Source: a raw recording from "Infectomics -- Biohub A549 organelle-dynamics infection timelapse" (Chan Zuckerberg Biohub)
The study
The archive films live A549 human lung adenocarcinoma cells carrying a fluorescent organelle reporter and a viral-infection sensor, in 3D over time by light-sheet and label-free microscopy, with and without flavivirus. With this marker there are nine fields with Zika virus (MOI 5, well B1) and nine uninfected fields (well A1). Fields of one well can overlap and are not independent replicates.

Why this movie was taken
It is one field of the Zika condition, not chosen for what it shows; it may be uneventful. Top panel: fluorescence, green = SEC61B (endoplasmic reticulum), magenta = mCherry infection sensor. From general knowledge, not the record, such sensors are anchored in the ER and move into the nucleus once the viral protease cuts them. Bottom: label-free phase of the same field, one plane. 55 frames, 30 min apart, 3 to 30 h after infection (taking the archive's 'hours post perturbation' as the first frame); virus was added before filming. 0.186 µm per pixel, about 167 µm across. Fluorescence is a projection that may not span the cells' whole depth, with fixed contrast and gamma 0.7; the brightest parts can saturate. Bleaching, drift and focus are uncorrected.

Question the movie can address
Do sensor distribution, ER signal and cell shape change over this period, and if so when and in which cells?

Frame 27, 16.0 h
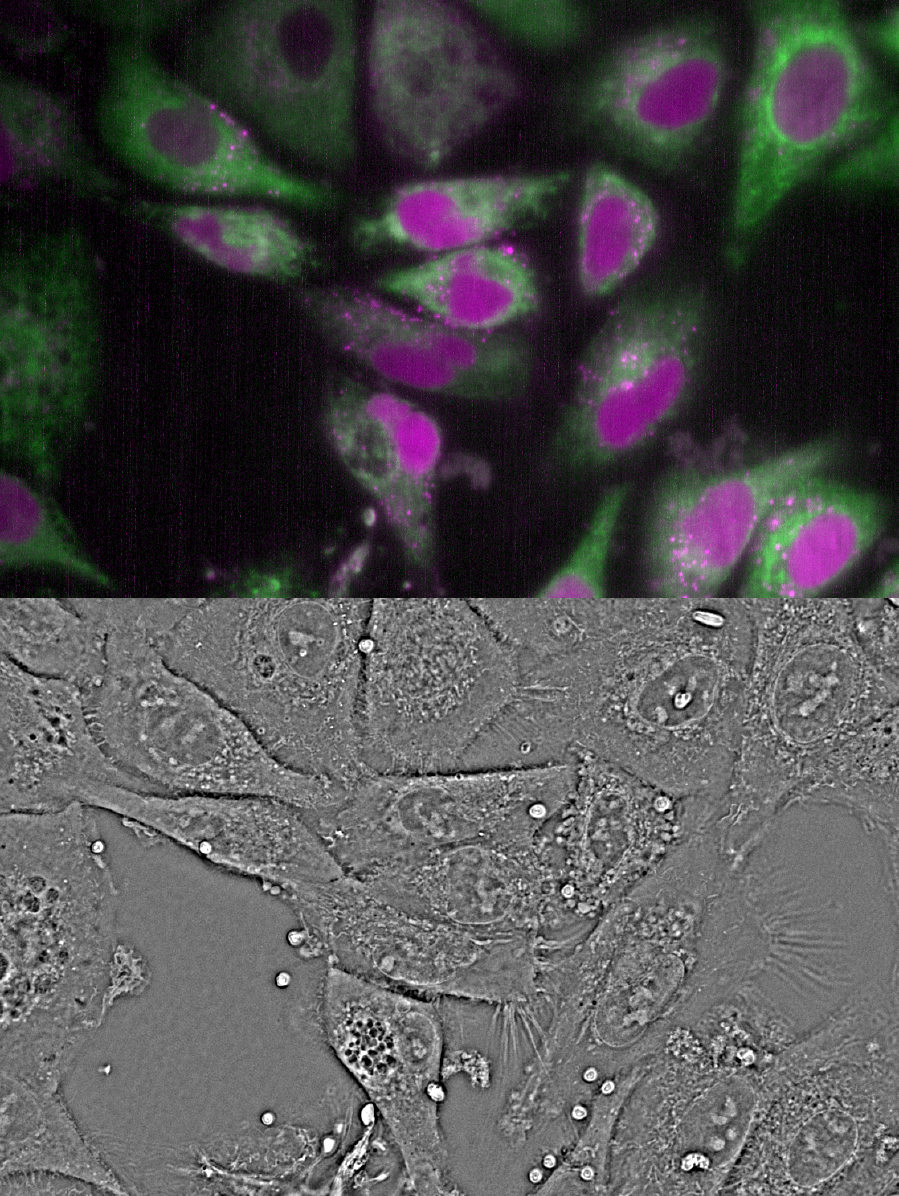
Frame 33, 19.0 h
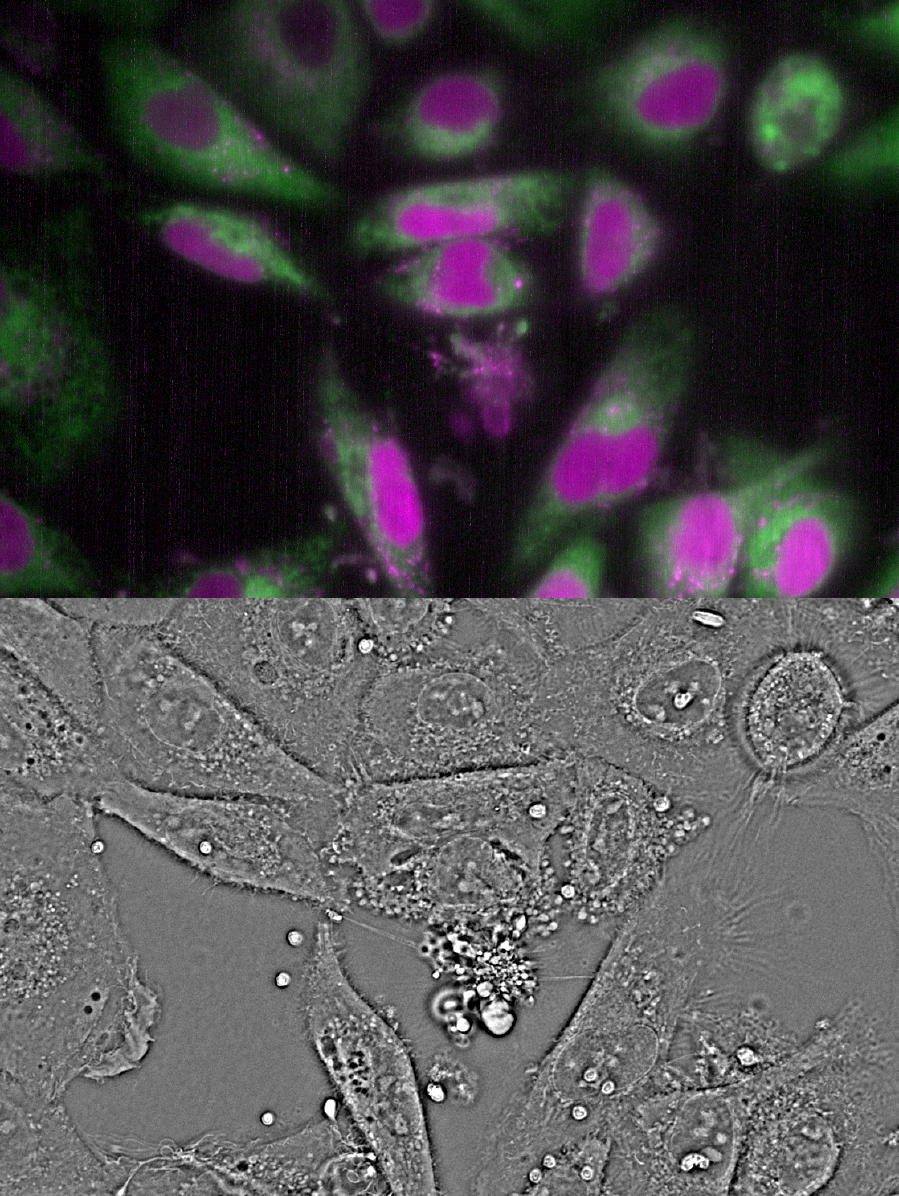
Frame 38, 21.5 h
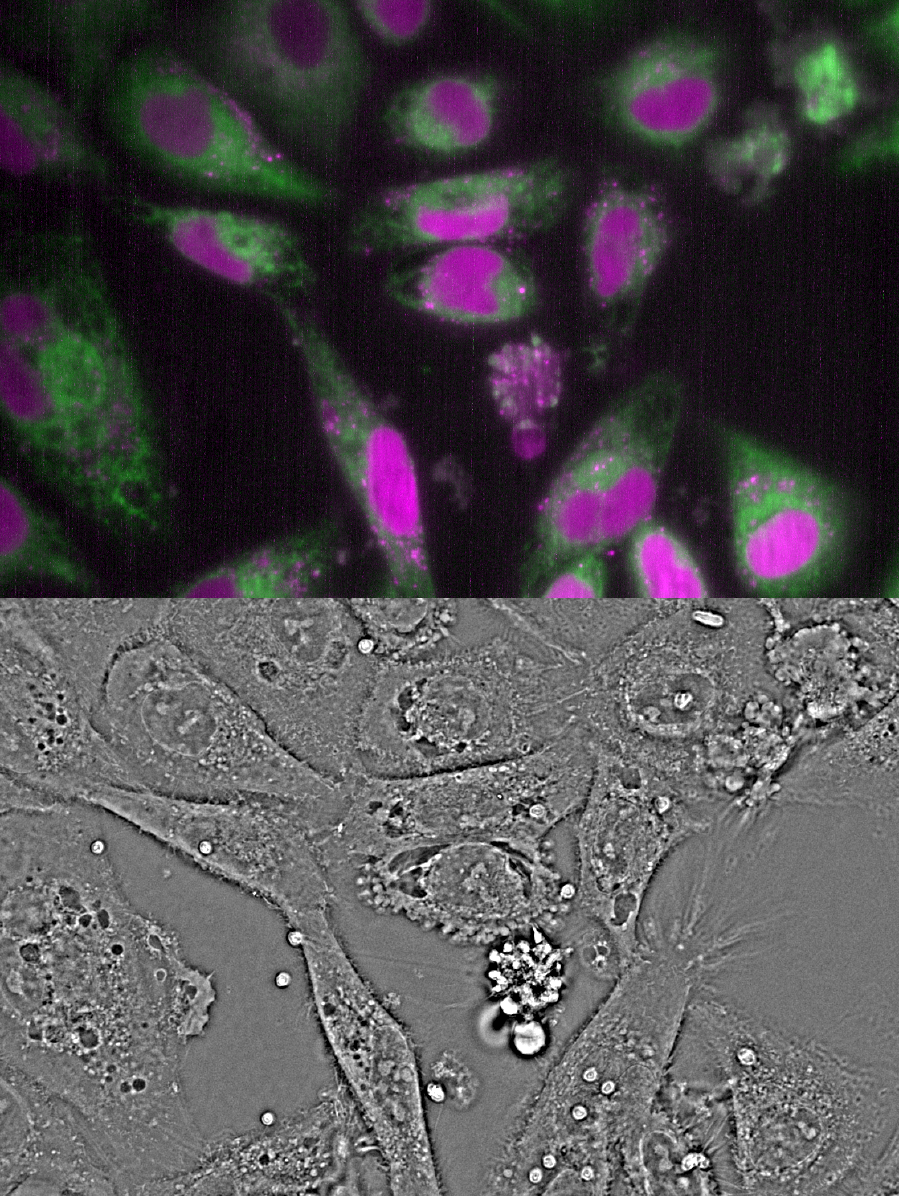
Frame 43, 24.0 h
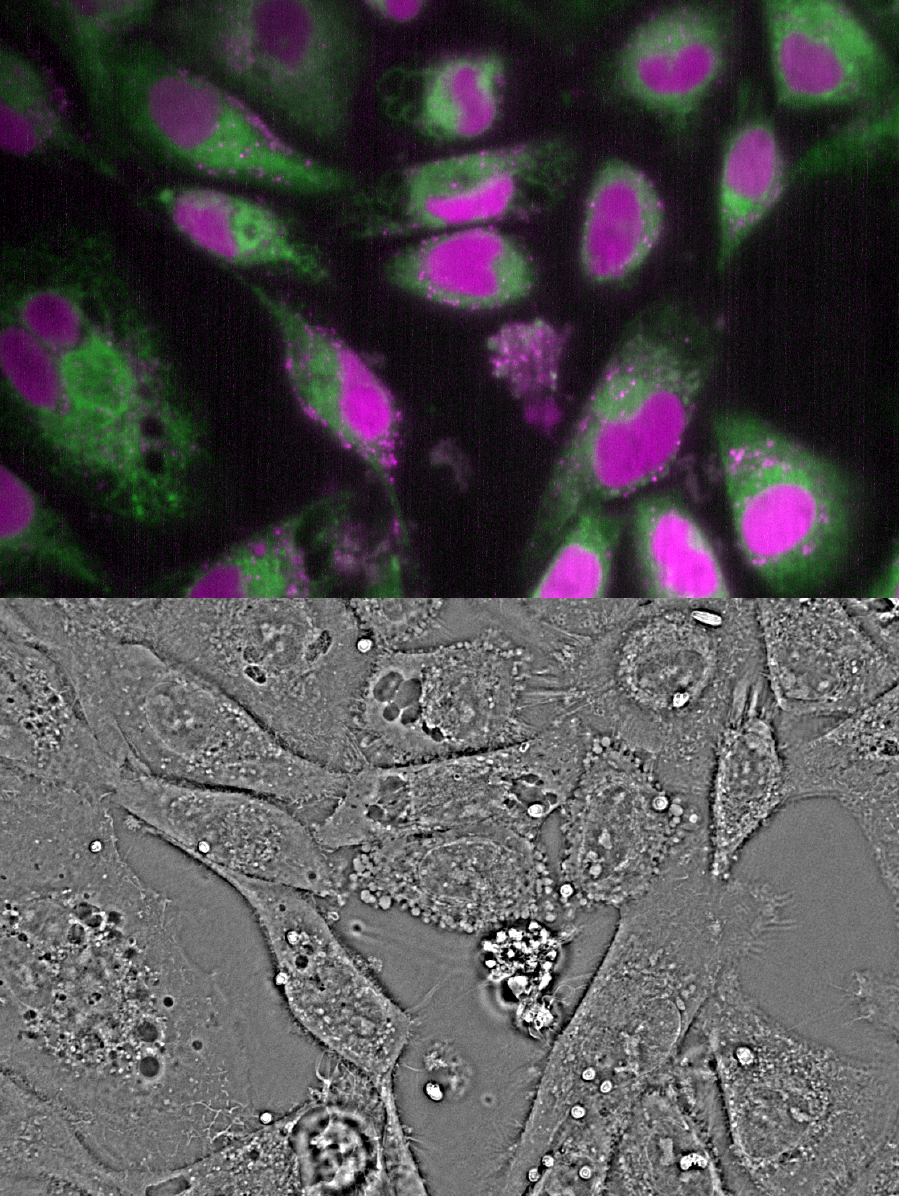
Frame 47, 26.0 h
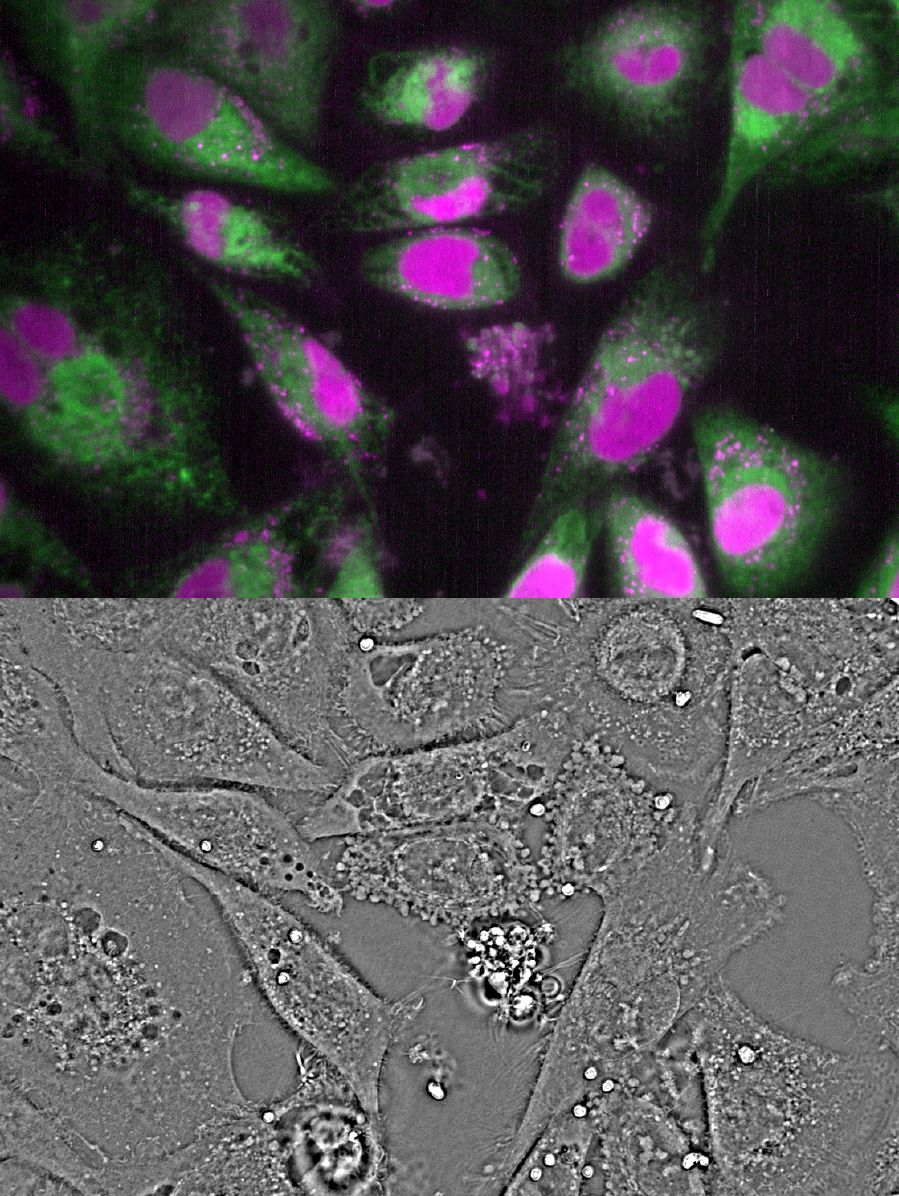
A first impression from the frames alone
A smooth, compact SEC61B body grows against the nucleus and moulds it into a kidney shape. Frames: the lower central daughter's nucleus is heart-shaped by 16 h. By 19 to 24 h an even SEC61B mass fits the notch exactly. Other cells follow, hours after nuclear sensor began rising at 7 to 8 h. The bean-nucleus cell's cleft deepens at 21.5 h and relaxes by 22.5 to 23 h, so the deformation is dynamic. Known: Zika gathers ER into perinuclear replication compartments. Inference: the mass itself presses on the envelope. Centrosomal crowding or a weakened lamina could do the same.

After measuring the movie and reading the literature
Zika-remodelled ER body beside a dented nucleus
In five cells of one Zika-infected field a dense lump of endoplasmic reticulum lies against the nucleus, which bends around it, a pairing already described in fixed Zika-infected cells; which of the two causes the other was not tested.

What counts against the strong reading comes first. The tests that would show a viral body pressing on the nucleus (NS3, dsRNA, centrosome and lamin staining) cannot be run on these movies. In the one cell tracked by measurement, the notch is measured from 14 h, but SEC61B in it exceeds the rest of the perinuclear rim only from 20.5 h, and is level again by 24.5 h. The body itself never brightens; the cytoplasm around it fades and vacuolates. 'Grows' and 'moulds' are therefore not shown.

What is seen: in five cells of this field a dense, even ER body lies against the nucleus, whose outline fits it. In the lower central daughter the notch is mostly 1.5-2.2 µm deep at 17-24 h, then about 1 µm. In the bean-nucleus cell the cleft is deepest at 19.5-22 h and nearly gone by 25-26 h while the body stays. That is clear relaxation in one cell of five.

Masked scoring at 24.5 h found this pairing in 7 of 21 infected and 1 of 24 control nuclei, against 1 of 26 and 0 of 24 at 8.5 h. Six of the seven are in this field. In the other two infected fields the count is 1 of 11, no more than control, although a few clear cells are visible there at other times. Mild concavity is as common early without virus, and one control cell is kidney-shaped for hours. So the claim is limited to this field.

The projection could distort timing: before about 17.5 h the mass partly overlies the nucleus, blur from the dark nucleus lowers the notch reading, and a turning nucleus could mimic relaxation. It is unlikely to create the pairing, which stays sharp for hours beside convex nuclei in the same frames.

The best explanation for the body is the Zika viroplasm (about 80%, inferred). A study of fixed cells states that the nucleus is typically bean-shaped beside an ER viroplasm at 24 h, and Sec61beta crescents rich in dsRNA and live gathering of ER are published. The cause of the dent is open: pressing by the body, centrosome and microtubule action, and a weakened or squeezed cell all remain. What is left as new is live timing and possible relaxation of the dent in one or two cells.

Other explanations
1. Centrosome, Golgi or microtubule action makes the notch and ER fills it: about 35%. For: notch measured before enrichment, early concavity in two B1_001002 cells, kidney-shaped control cell at a punctate juxtanuclear zone, published viroplasms surround the centrosome. Against: spherical viroplasms form without centrosomes, though nuclear shape there was not seen in the passages read. No centrosome marker here.
2. Weak lamina, or a sick, vacuolating cell squeezing ER and nucleus together: about 25%. For: vacuoles enlarge late and the ER elsewhere is lost. Against: the tracked nucleus grew (about 80 to 115 µm2, projected) while notched, and the notch precedes large vacuoles.
3. Projection or focus effect on timing: plausible (about 25%) for onset before frame 30 and for apparent relaxation, since a turning nucleus could hide a dent. Unlikely (under 5%) for existence: edges stay sharp over many frames beside convex nuclei.
4. Reporter aggregation unrelated to virus: about 5%; no such dense body seen by eye in three control fields.

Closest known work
Nearest: PMC8699624 (opened at passages). Zika in SNB19 cells, fixed 24 h: ER-marked viroplasm, toroidal in 60% and spherical in 19% of infected cells, and 'the nucleus is typically distorted into a concave bean-like shape adjacent to the viroplasm'. Same body, shape and time; differs in cell type and in being fixed and stained for virus. Its live imaging was of microtubule tips at 24 h. Left as new: only live timing of the dent, in few cells.
PMC7708840 (opened at passages): U87 cells, Sec61beta-GFP crescent overlapping dsRNA, NS2B and NS4B; nuclear shape not in passages read.
PMC10754076 (opened at passages): live ER clusters converge into perinuclear compartments of 50-300 µm2; nuclear dent not in passages read.
PMC13517270 (opened at passages): NS3 alone assembles a similar compartment; no match for kidney, indent, deform or concav.
PMC9640912 (opened at passages): dengue, cleavable nuclear sensor from about 8 h with rising perinuclear ER.
PMC5915449 (search abstract only): perinuclear flaviviral factory in Vero cells.

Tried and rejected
Automatic segmentation of SEC61B holes and of the sensor/ER ratio missed or merged nuclei and outlined gaps, so solidity from them was not compared between groups; they only proposed crops for masked scoring. The single-cell track reads zero on shallow notches, so zeros do not prove a round nucleus. An earlier draft argued that the nucleus dented after ER gathered; a check does not support that order and the claim is withdrawn. Not done: alignment to sensor onset per cell across all fields, area of the body over time, measured tracks of the other four cells.

